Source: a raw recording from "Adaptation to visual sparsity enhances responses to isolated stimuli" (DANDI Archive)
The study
The authors use two-photon calcium imaging in the optic lobe of living, head-fixed Drosophila viewing light and dark patterns, and ask how neurons of the ON (brightening) and OFF (darkening) motion pathways adapt to stimulus sparsity, that is, whether contrast changes are rare and isolated or dense.

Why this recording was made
It is one of many, covering several cell types and flies; nobody chose it for what it shows, and it may be uneventful. A SPARC-labelled subset of direction-selective T4/T5 neurons expresses GCaMP6f (brighter = more calcium) in a 2-7-day-old female (nSyb-PhiC31/+; R59E08 SPARC-I-GC6f; R42F06/+). One optical plane. Top: background-subtracted fluorescence. Bottom: difference from each pixel's median in this clip (grey none, white brighter, black dimmer). First minute of about 17; 195 frames, each averaging 4 raw frames, about 0.31 s apart at the stated 13 frames/s (the file also carries a conflicting rate of 3). Smoothed, enlarged 2x, fixed contrast; scale not recorded; may be rotated or mirrored. Stimulus identity and times are not recorded. Speckle is photon noise; paired black and white edges may be tissue motion; faint stripes may be stray stimulus light. No motion or bleaching correction was added to the authors' own.
Question: does calcium in the labelled neurons change during this minute, and if so where, when and for how long?

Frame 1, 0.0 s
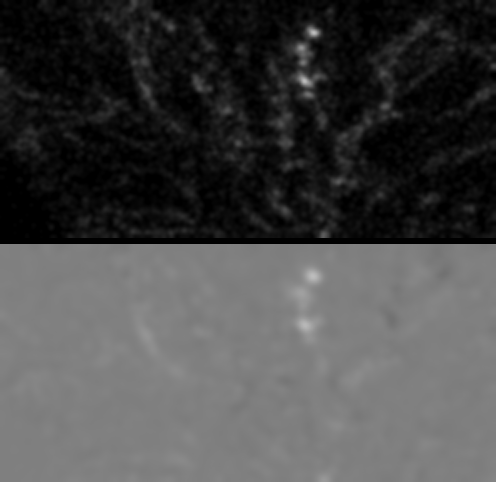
T4 and T5 are the first direction-selective neurons of the fly's motion pathways. From other work, T4 dendrites in the innermost medulla layer collect ON signals and T5 dendrites in the first lobula layer collect OFF signals. Each cell compares inputs from neighbouring points in visual space, and its axon ends in one of four lobula plate layers according to preferred direction. Depolarization opens voltage-gated calcium channels, and GCaMP6f reports the resulting calcium, rising quickly and decaying over a few hundred milliseconds. The experiment asks how these responses adapt when contrast changes are rare or dense. SPARC labels only some cells, so sparse neurites stand out as thin processes and beaded strands, with no somata I can identify with confidence.

One short chain of varicosities already holds high calcium as the clip opens: its beads are the brightest in the plane and lie well above their own median, without matching dark edges that would suggest movement. They are probably dendritic or terminal swellings of one or a few neighbouring cells. A thin curved neurite some distance away is weakly elevated, while most other branches sit near baseline. The onset was missed, and whether a stimulus or spontaneous activity drove it is unknown.

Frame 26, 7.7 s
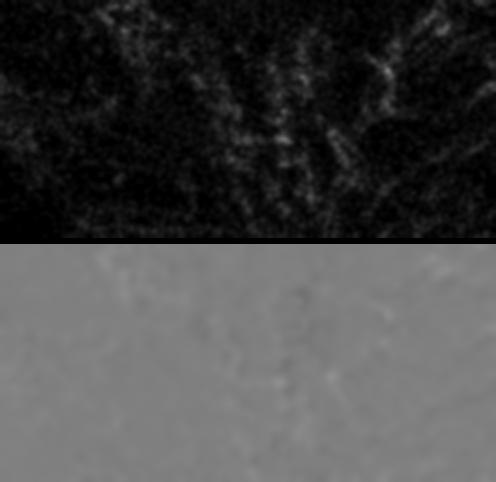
The chain active at the start recovers within a second, as expected once calcium channels close and pumps clear the ion. Its excess at the top bead falls in steady steps, from about 2.7 times its resting fluorescence to none by 0.9 s, while the beads keep their places; GCaMP6f following calcium explains that better than movement does. As it fades, lower central varicosities and a curved neurite beside them are weakly raised at 0.6-1.2 s. Branch outlines change in the same steps and the thin curved neurite fades, so a shift in depth may contribute to these weaker differences.

One labelled neurite then probably undergoes a slow local rise while its neighbours stay near baseline. A short hooked segment, on the branch beside the beaded strands, is near its median at 2.5 s, about doubles by 4.0 s and is back by about 6.8 s. The surrounding arbor largely keeps its shape, which favours calcium. Because GCaMP6f decays faster than this, the cell probably stayed mildly depolarized or was driven repeatedly; local synaptic drive would explain the restricted site, but its trigger is unknown. Branch outlines change again at 7.7 s, so the weak differences there are not clear activity.

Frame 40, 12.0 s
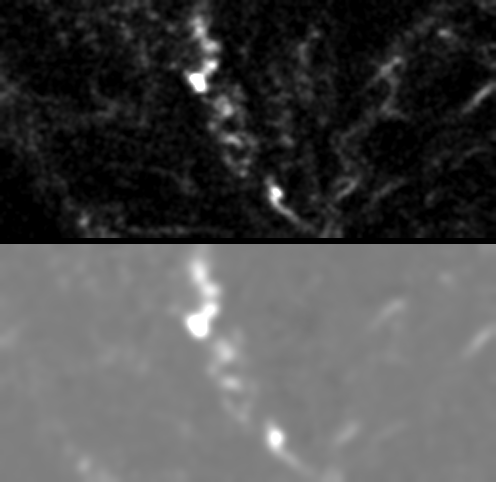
Labelled T4/T5 neurites become active one site after another. A small spot below the branch is briefly raised at about 8.3-8.9 s. On the branch beside the beaded strands, calcium probably rises by 9.8 s, stays about twice its resting level from 10.2 to 10.8 s and is largely gone by 12.0 s. A tight group of varicosities elsewhere is raised at 11.4 s and back near baseline by 12.0 s, a time course closer to a single GCaMP6f transient.

The strongest change comes last. A swelling begins to rise at 11.4 s and is bright, with its thin process, by 11.7 s; only one sample later, at 12.0 s, does a separate chain of varicosities jump to about seven times its resting fluorescence, with weaker beads between the two. Voltage would cross one small arbor in milliseconds, so this lag suggests neighbouring cells driven in turn rather than one cell's axon and terminal. The large excess in the chain, without matching dark edges, favours calcium entry, although dimmer branches changed outline in the same step.

Staggered activation would fit a pattern crossing different receptive fields, but without stimulus times, independent or spontaneous activity fits equally well.

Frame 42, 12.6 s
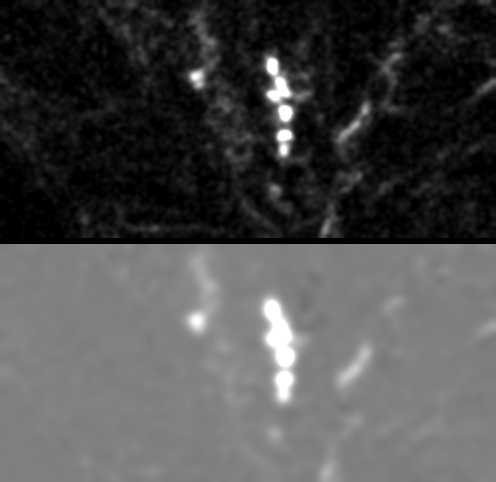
Calcium now rises in a second strand of labelled T4/T5 varicosities while the chain active at 12.0 s recovers. The new beads show no excess at 12.0 s, rise together by 12.3 s and are by far the brightest in the plane at 12.6 s, some six to nine times above their resting fluorescence. Such a joint rise suggests a shared depolarization, probably of one cell's terminal or dendrite, opening calcium channels along its length. A straight neurite segment toward the neighbouring branch rises in step; whether it belongs to that cell cannot be told.

The swelling and its thin process recover first, already falling by 12.3 s while the chain's lowest bead is still at its peak; the chain itself then fades, that bead last. The swelling therefore both starts and stops about one sample before the chain, which supports separate cells driven in turn, and neither is likely to feed the new strand. Opposite changes in neighbouring strands argue against a global brightness change. Some outlines still shift, but depth movement alone poorly explains so large a rise. Sequential drive by a moving pattern remains possible, though stimulus timing is unknown.

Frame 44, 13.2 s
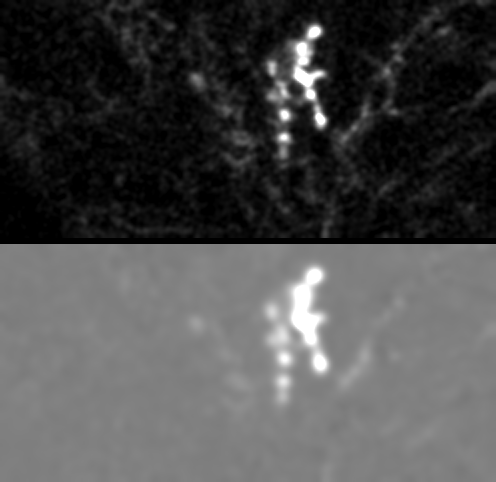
A third set of T4/T5 varicosities now fills with calcium as the second strand recovers. This new strand is branched and lies right beside the second. Its beads are only faint at 12.9 s, and nearly the whole strand is strongly bright by 13.2 s. Such an abrupt, joint rise suggests that one cell's terminal or dendrite depolarized and opened its calcium channels throughout, though closely packed neighbours could do the same.

The second strand begins to dim by 12.9 s and has lost much of its excess by 13.2 s, with two lower beads holding on longest, perhaps because they took up more calcium or clear it more slowly. The straight neurite fades alongside it, which weakly supports a shared cell or shared drive.

The swelling, second strand and third strand peak in spatial order, roughly 0.6 s apart. In this retinotopic system that would suit a pattern sweeping across receptive fields, but the straight neurite beyond them rose earlier, and chance remains possible.

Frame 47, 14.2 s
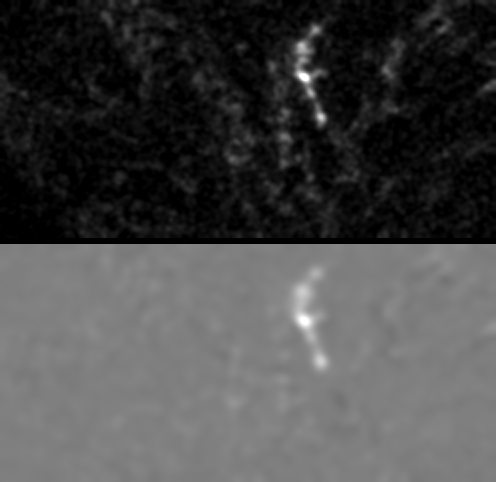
The T4/T5 strands now recover, and no further labelled strand takes over. The third strand stays strongly bright at 13.5 s, dims clearly by 13.8 s and keeps only part of its excess at 14.2 s. This decay over several hundred milliseconds is what GCaMP6f would show once the cell repolarizes, its calcium channels close, and pumps and buffers clear the calcium. The display saturates at the start, so the exact peak is hidden. The swelling at the branch point holds on longest while the end bead nearest the second strand's top fades further; a larger swelling may clear calcium more slowly or have taken up more.

The second strand is nearly at baseline by 13.8 s, with its lower beads last. The straight neurite fades too, although dim outlines shift there, so depth may contribute.

The end of the sequence would fit a pattern leaving the sparsely labelled receptive fields, but a chance cluster of activity would end the same way.

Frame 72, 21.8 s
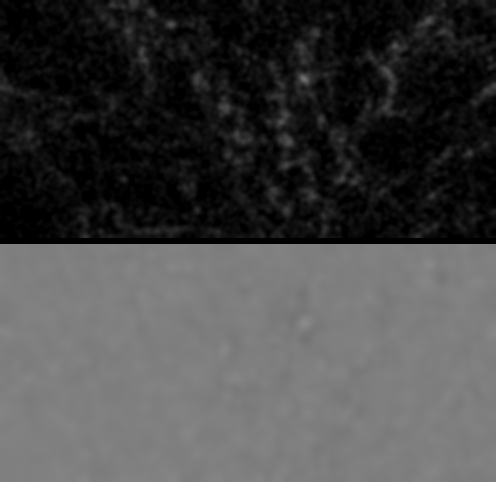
The third T4/T5 strand takes several seconds to return to baseline, much longer than GCaMP6f needs to report the end of one brief calcium pulse. Its excess levels off near 15 s, rises again to a small second peak at about 16.0-16.3 s, then weakens through 17.8 s and is essentially gone by 19.4 s. Top, junction and end bead all share the second rise while the neighbouring second strand stays flat and surrounding outlines hold, so one cell was probably depolarized again or kept driven, with calcium channels still admitting calcium. Slow clearance after a large load could lengthen the tail but cannot produce a renewed rise. I earlier read the first fall as simple decay after repolarization; this tail makes that incomplete.

A separate small varicosity is weakly raised at 16.6 and 17.8 s and back by 19.4 s, probably a minor local calcium rise. From then to 21.8 s the labelled arbor is quiet: the faint spot left at the junction has dark flanks, suggesting movement.

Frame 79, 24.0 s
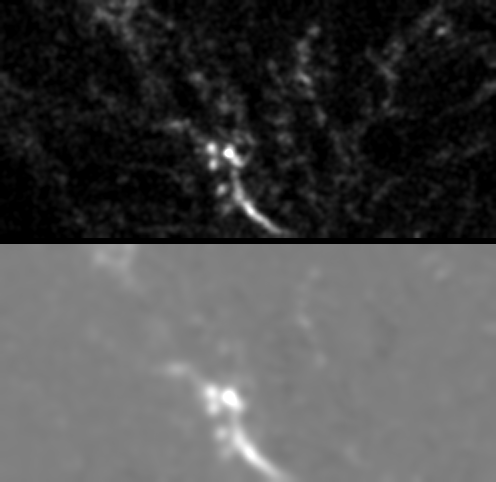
A compact group of labelled T4/T5 varicosities and an adjoining smooth neurite now take up calcium, ending the quiet spell. Both are indistinguishable from background at 23.4 s, visible at 23.7 s and strongly bright by 24.0 s. A joint rise in beads and shaft would fit one depolarized cell, with calcium channels opening in its arbor and the process leading to it. The large gain, without matching dark edges, makes movement a poor explanation.

A slanting neurite leading toward this group rises first, faintly at 23.4 s. By 24.0 s its far part has faded while the part nearest the beads is raised. Voltage spreads along so short a neurite in milliseconds, so this delay of several hundred milliseconds more likely reflects different cells driven in turn, perhaps by a moving pattern, though depth shifts may contribute to the faint part. The third strand, strongly active at 13.2 s, has been weakly raised again since about 22.8 s, so the activity is not confined to one cell.

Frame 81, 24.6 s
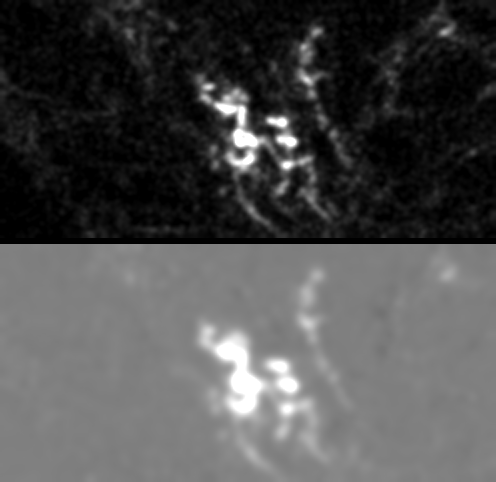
Calcium activity now passes through neighbouring T4/T5 strands, about one per 0.3 s sample. A contorted, branched strand is barely visible at 24.0 s, apart from a bright hook where it meets the compact group, and saturates the display along much of its length at 24.3 s. By 24.6 s the beads and side branches of a middle strand, faint one sample before, are bright too. Each joint rise suggests calcium channels opening throughout one depolarized arbor. A thin link appears between the two strands, but their delay favours separate cells.

The compact group's outer beads and the smooth neurite peaked at 24.0 s and fade from 24.3 s; the neurite falling while the hook brightens weakens my one-cell reading. Farther along, the third strand, active before at 13.2 s, strengthens more gradually.

This spatial order, resembling that near 12-13 s, makes a pattern sweeping across receptive fields more plausible, though stimulus timing remains unknown. The size of the rises argues against depth movement alone.

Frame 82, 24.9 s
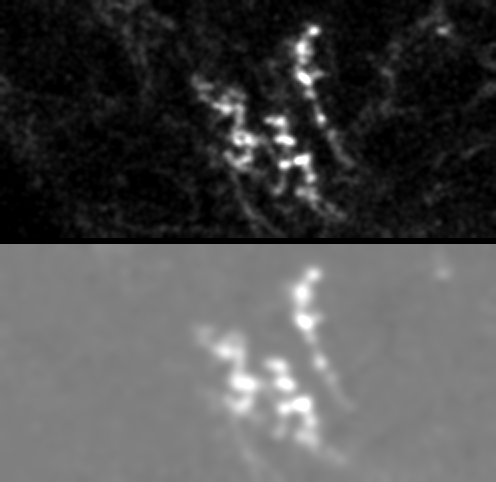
Calcium activity moves on through the T4/T5 arbors: the contorted strand recovers while the third strand, the one active at 13.2 s, surges again. Its upper beads roughly double their excess in one sample and reach well over half of the earlier peak, so the same cell is probably being driven a second time, less strongly. The contorted strand loses much of its excess in one 0.3 s sample, along with the neurite below it and the thin link to the next strand. That fits calcium channels closing and GCaMP6f following, though the saturated peak hides the true rate.

The middle strand does not act as one unit. Its upper beads dim slightly, while the side branch and the beads below it more than double their excess, so two closely packed cells, driven one after the other, are more likely than the single arbor I implied at 24.6 s. Uneven calcium entry within one cell remains possible.

Opposite changes in adjacent processes argue against a global brightness change, although small outline shifts suggest some movement. The order still suits a pattern crossing neighbouring receptive fields, but the third strand's weak rise from 22.8 s makes it imperfect.

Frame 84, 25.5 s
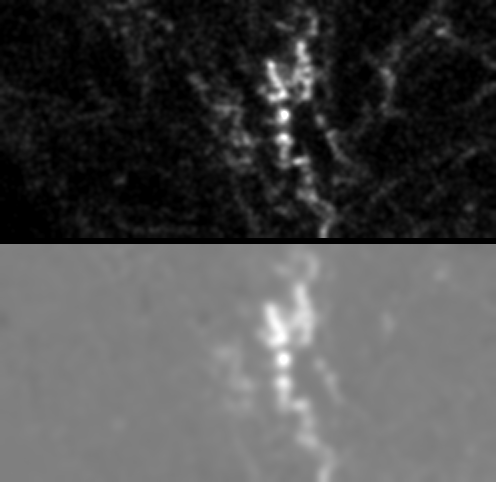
The second T4/T5 strand, strongly active at 12.6 s, now takes up calcium again as the contorted, middle and third strands recover. Its upper arm shows no excess at 24.9 s, rises by 25.2 s and is bright at 25.5 s, in line with the same two round beads as before. The match in position and bead pattern suggests the same cell's arbor depolarized a second time. The straight neurite that rose with it at 12.6 s stays at baseline, so that neurite probably belongs to another cell. A lower process, left from the middle strand, continues into a smooth neurite leaving the field; whether it joins the second strand cannot be told.

The contorted strand fades almost to baseline over 0.6 s, as GCaMP6f would after calcium entry slows. Beside the upper arm, the third strand's compact beads give way to a mesh of fine branches that makes up the other arm of a fork. Another overlapping cell or a small depth shift could produce that change of shape.

The third strand peaked before the second here, the reverse of their order at 12.6-13.2 s, so the two episodes are not one fixed sequence. Different drive could change the order, but no stimulus record shows it.

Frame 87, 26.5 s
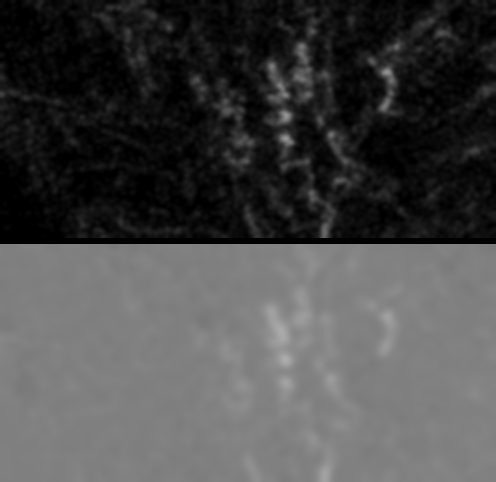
The second strand's arbor now recovers, and no strong new strand follows it. Its upper arm and two round beads dim over about a second, at a pace compatible with calcium channels closing and GCaMP6f following as pumps and buffers clear the ion. The other arm of the fork, and the lower process, lose most of their excess earlier, by 26.2 s, which suits overlapping cells better than one. The smooth neurite at the field edge behaves differently again: it peaks at 26.2 s, when the beads have already lost nearly half of their excess, and falls only by 26.5 s. A connecting neurite of the same cell should not lag by half a second, so it more likely belongs to another cell, unless a depth shift brought it into the plane.

Meanwhile the distant curved neurite strengthens steadily to a modest level through 26.5 s. Its continued rise while the arbor falls makes a small calcium increase in another cell plausible. Beads and fine branches change outline at 26.5 s, however, so movement cannot be excluded.

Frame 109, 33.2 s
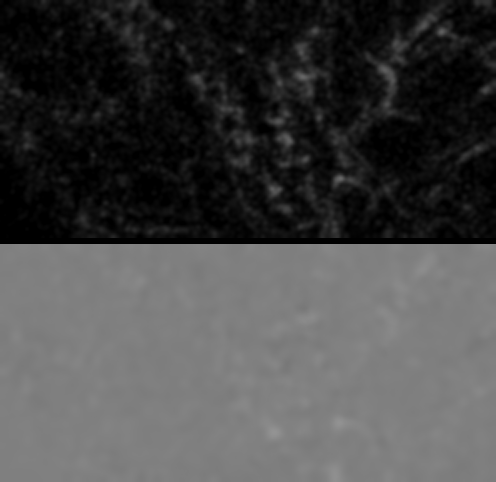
The T4/T5 arbors settle close to baseline, with no new strong strand. The forked arbor has lost nearly all its excess by 27.7 s, so calcium entry has probably slowed there and pumps have caught up. Only a faint excess returns in its upper part at 28.6 s.

A short neurite segment on the branch beside the beaded strands stays modestly raised from 26.5 s, strengthens briefly to about three times its resting level near 31.7 s and is back near its median by 33.2 s. That far outlasts one GCaMP6f transient, so one cell may be held mildly depolarized or driven repeatedly, with an extra push near the end.

Movement is a serious rival. The branches take similar shapes at 27.7 and 31.1 s, and another set of shapes at 28.6 and 32.0 s, as if the tissue shifts back and forth in depth. The segment changes from spot to line with them, and other outlines replace it at 33.2 s. The distant curved neurite also changes this way, weakening my calcium reading at 26.5 s.

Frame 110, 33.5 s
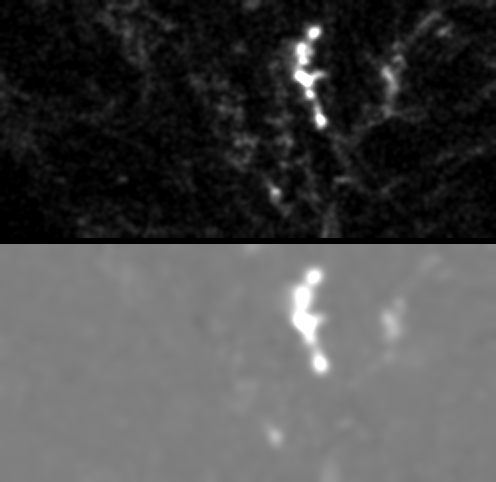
Calcium surges through the third T4/T5 strand, ending the quiet spell. Its bead pattern and side spur match the strand active at 13.2 s and, less strongly, at 24.9 s, so the same cell is probably driven again. Its varicosities were faint at 33.2 s; one 0.3 s sample later they saturate the display from end to end, including the spur and the thin link to the lowest bead. This joint rise probably reflects one cell's terminal or dendrite depolarizing and opening its calcium channels throughout, although tightly packed neighbours could fire together. The large gain lacks matching dark edges, so movement cannot explain it.

The dim process beyond the lowest bead is not clearly raised. It may admit less calcium than the varicosities, or belong to another cell.

The curved neurite on the neighbouring branch about doubles but changes outline, so depth may contribute. The swelling that was bright at 12.0 s also rises, to nearly four times its resting level.

Here the third strand fires first, with no neighbouring strand lighting up strongly just before. Near 12 and 24 s, the chain or compact group on its other side led and it followed, so any sequence must differ this time.

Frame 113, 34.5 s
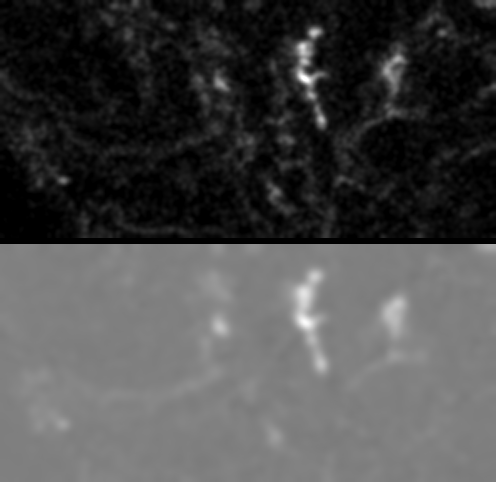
The active T4/T5 strand holds high calcium for about 0.6 s, then begins to recover along its whole length. Its varicosities, spur and links still saturate the display at 33.8 s, dim slightly by 34.2 s and clearly by 34.5 s, though they remain well above baseline. This shared decline supports one cell whose calcium channels are closing while pumps and buffers clear the load, with GCaMP6f following. The junction at the spur stays brightest, perhaps because it is larger or took up more calcium.

The looped neurite on the neighbouring branch strengthens by 33.8 s and stays raised as the strand falls, so a modest calcium rise in another cell is plausible. The arc below it also appears, however, so depth may contribute.

At 34.5 s a small varicosity, a long smooth neurite and a distant patch appear together, on the side of the field opposite the branch. The varicosity jumps to almost six times its resting fluorescence while the central strands keep their outlines, so calcium entering one or more new cells is more likely than a tissue shift, though the fainter neurite could be affected by depth.

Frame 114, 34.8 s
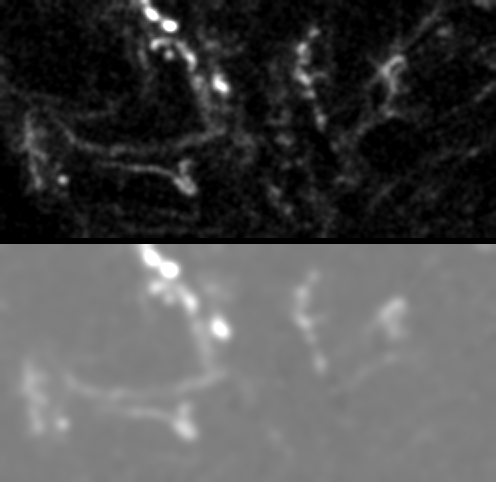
Calcium now floods a different beaded T4/T5 strand while the one active since 33.5 s keeps recovering. The new strand's varicosities show no clear excess at 34.5 s. By 34.8 s its two end beads saturate the display, and a hooked side branch and lower beads are bright. A fainter process continues from them into the long smooth neurite, which leads toward the strengthening distant patch. Probably one cell is depolarized, opening calcium channels in two arbors joined by its connecting neurite, with the largest gain in the beads; the link to the patch is not certain.

The small varicosity beside the strand was raised one sample earlier and now saturates, so it may belong to another cell. It, the neurite and the patch all keep gaining, as calcium entry would predict.

A club-ended neurite below also lights up, to several times its resting fluorescence, and is probably another active cell. Outlines change on the far branch, so depth may contribute to the dimmest structures, but not to a gain of this size. Activity has moved from the third strand to the side where the sequences near 12 and 24 s began, so any sweep would now run the opposite way.

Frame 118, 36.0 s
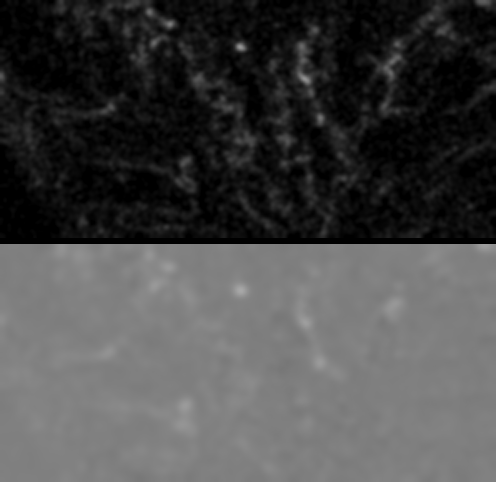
Calcium reaches one more set of T4/T5 neurites, then the whole active group recovers. At 35.1 s a smooth curved neurite, faint one sample before, becomes bright. The club-ended neurite doubles its excess, and a hairpin continuous with its club lights up. Club and hairpin then fade together over about 0.9 s, suggesting one looping process. Their outlines hold steady during the fall, as expected if calcium entry stops and GCaMP6f follows clearance.

The long smooth neurite loses most of its excess by 35.1 s, while the beaded strand's end beads stay saturated until they dim at 35.4 s. A thin process could clear calcium faster, but this mismatch weakens my link between strand and patch. Because neighbouring neurites swap brightness in that step, a depth shift may exaggerate the onset.

By 36.0 s only weak excess remains, including the strand active at 33.5 s and an isolated varicosity that appeared at 35.1 s. Over this cluster activity ran from the third strand to the neurites farthest from it, whereas near 12 and 24 s it ran mainly toward the third strand. Such a reversal would suit a pattern moving back across retinotopic receptive fields and driving cells of a different preferred direction, but stimulus timing is unknown.

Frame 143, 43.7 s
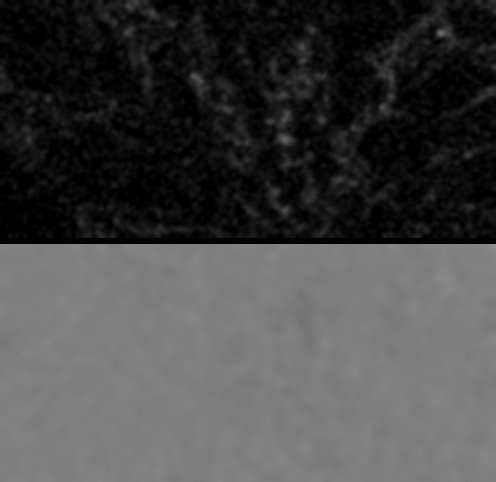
The labelled T4/T5 arbors return to rest and stay there for several seconds, so calcium entry has probably fallen to its resting level and pumps have cleared the load. Most of the excess left at 36.0 s, including that in the club-ended process, is gone by 37.2 s. The strand active since 33.5 s keeps only one weak bead then, and the isolated varicosity is the slowest, still faint at 38.5 s and at baseline by 40.0 s. That small, slow tail fits weak continued drive or slow clearance in one compartment.

One straight, thin process beside that strand is modestly raised at 38.5 s, weaker at 40.0 and 41.2 s, and gone by 42.5 s. It could be a mild calcium rise in another cell, but the adjacent strand sits slightly below its median at 41.2 s, so a tissue shift is a strong rival.

By 43.7 s no strand has clear excess, so activity here comes in short clusters separated by quiet, whether set by stimuli or by the cells themselves.

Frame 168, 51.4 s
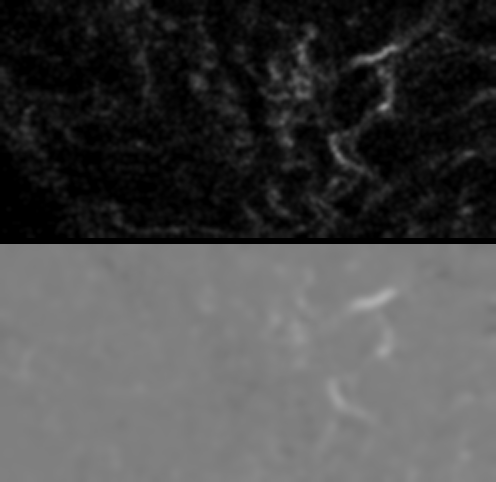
Calcium activity returns in a short cluster after about ten seconds of quiet, and it moves between cells in order. Nothing is clearly raised at 44.9 s; at 45.8 s part of the central mesh of T4/T5 varicosities and a curved neurite on the neighbouring branch rise together and peak by 46.2 s. Small beads at the far field edge follow at 46.5 s, an isolated varicosity at 46.8 s, the same one that lit up at 35.1 s, and a short straight neurite peaks at 47.1 s. By 47.4 s a distant compact cluster and its smooth neurite, on the side opposite the branch, are bright as the first group fades. Separate, staggered peaks suggest several cells depolarizing in turn, with calcium channels opening in each. The path is roughly the one seen at 33.5-35.1 s, away from the branch, although the edge beads do not fit a simple sweep.

Most of this is near baseline by 48.9 s. The mesh reaches its median at 48.6 s, then is weakly raised again from 48.9 to about 51.4 s, so mild renewed drive is possible. Two neurite segments on the neighbouring branch sharpen from 50.2 to 51.4 s, probably modest calcium rises in one or two cells, though changing outlines make a depth shift a real rival.

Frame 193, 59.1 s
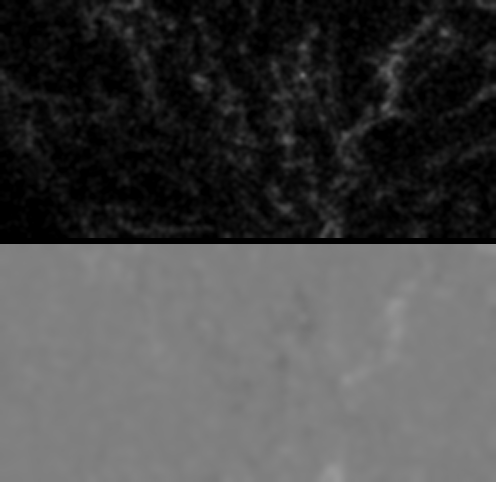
The labelled T4/T5 arbors spend these eight seconds mostly near rest, with only slow, modest changes. The mesh's weak excess is largely gone by 52.6 s, so calcium entry there has probably subsided. On the neighbouring branch, the curved lower neurite declines from 51.4 s and is near its median by 55.4 s; the short slanting neurite stays raised through 53.8 s, shrinks to a spot by 55.4 s and is gone by 57.8 s.

Mild sustained depolarization could hold calcium up that long, but tissue movement is at least as likely: the branch just beyond the slanting neurite is below its median at several of these times, and outlines change as the excess fades. That weakens my calcium reading at 51.4 s.

By 57.8 s, paired short processes appear at the field edge and persist. At 59.1 s much of the branch is weakly raised while the central strands are slightly below their median, which suits a depth shift better than a new response. No strand surges as at 12, 24 or 33 s.

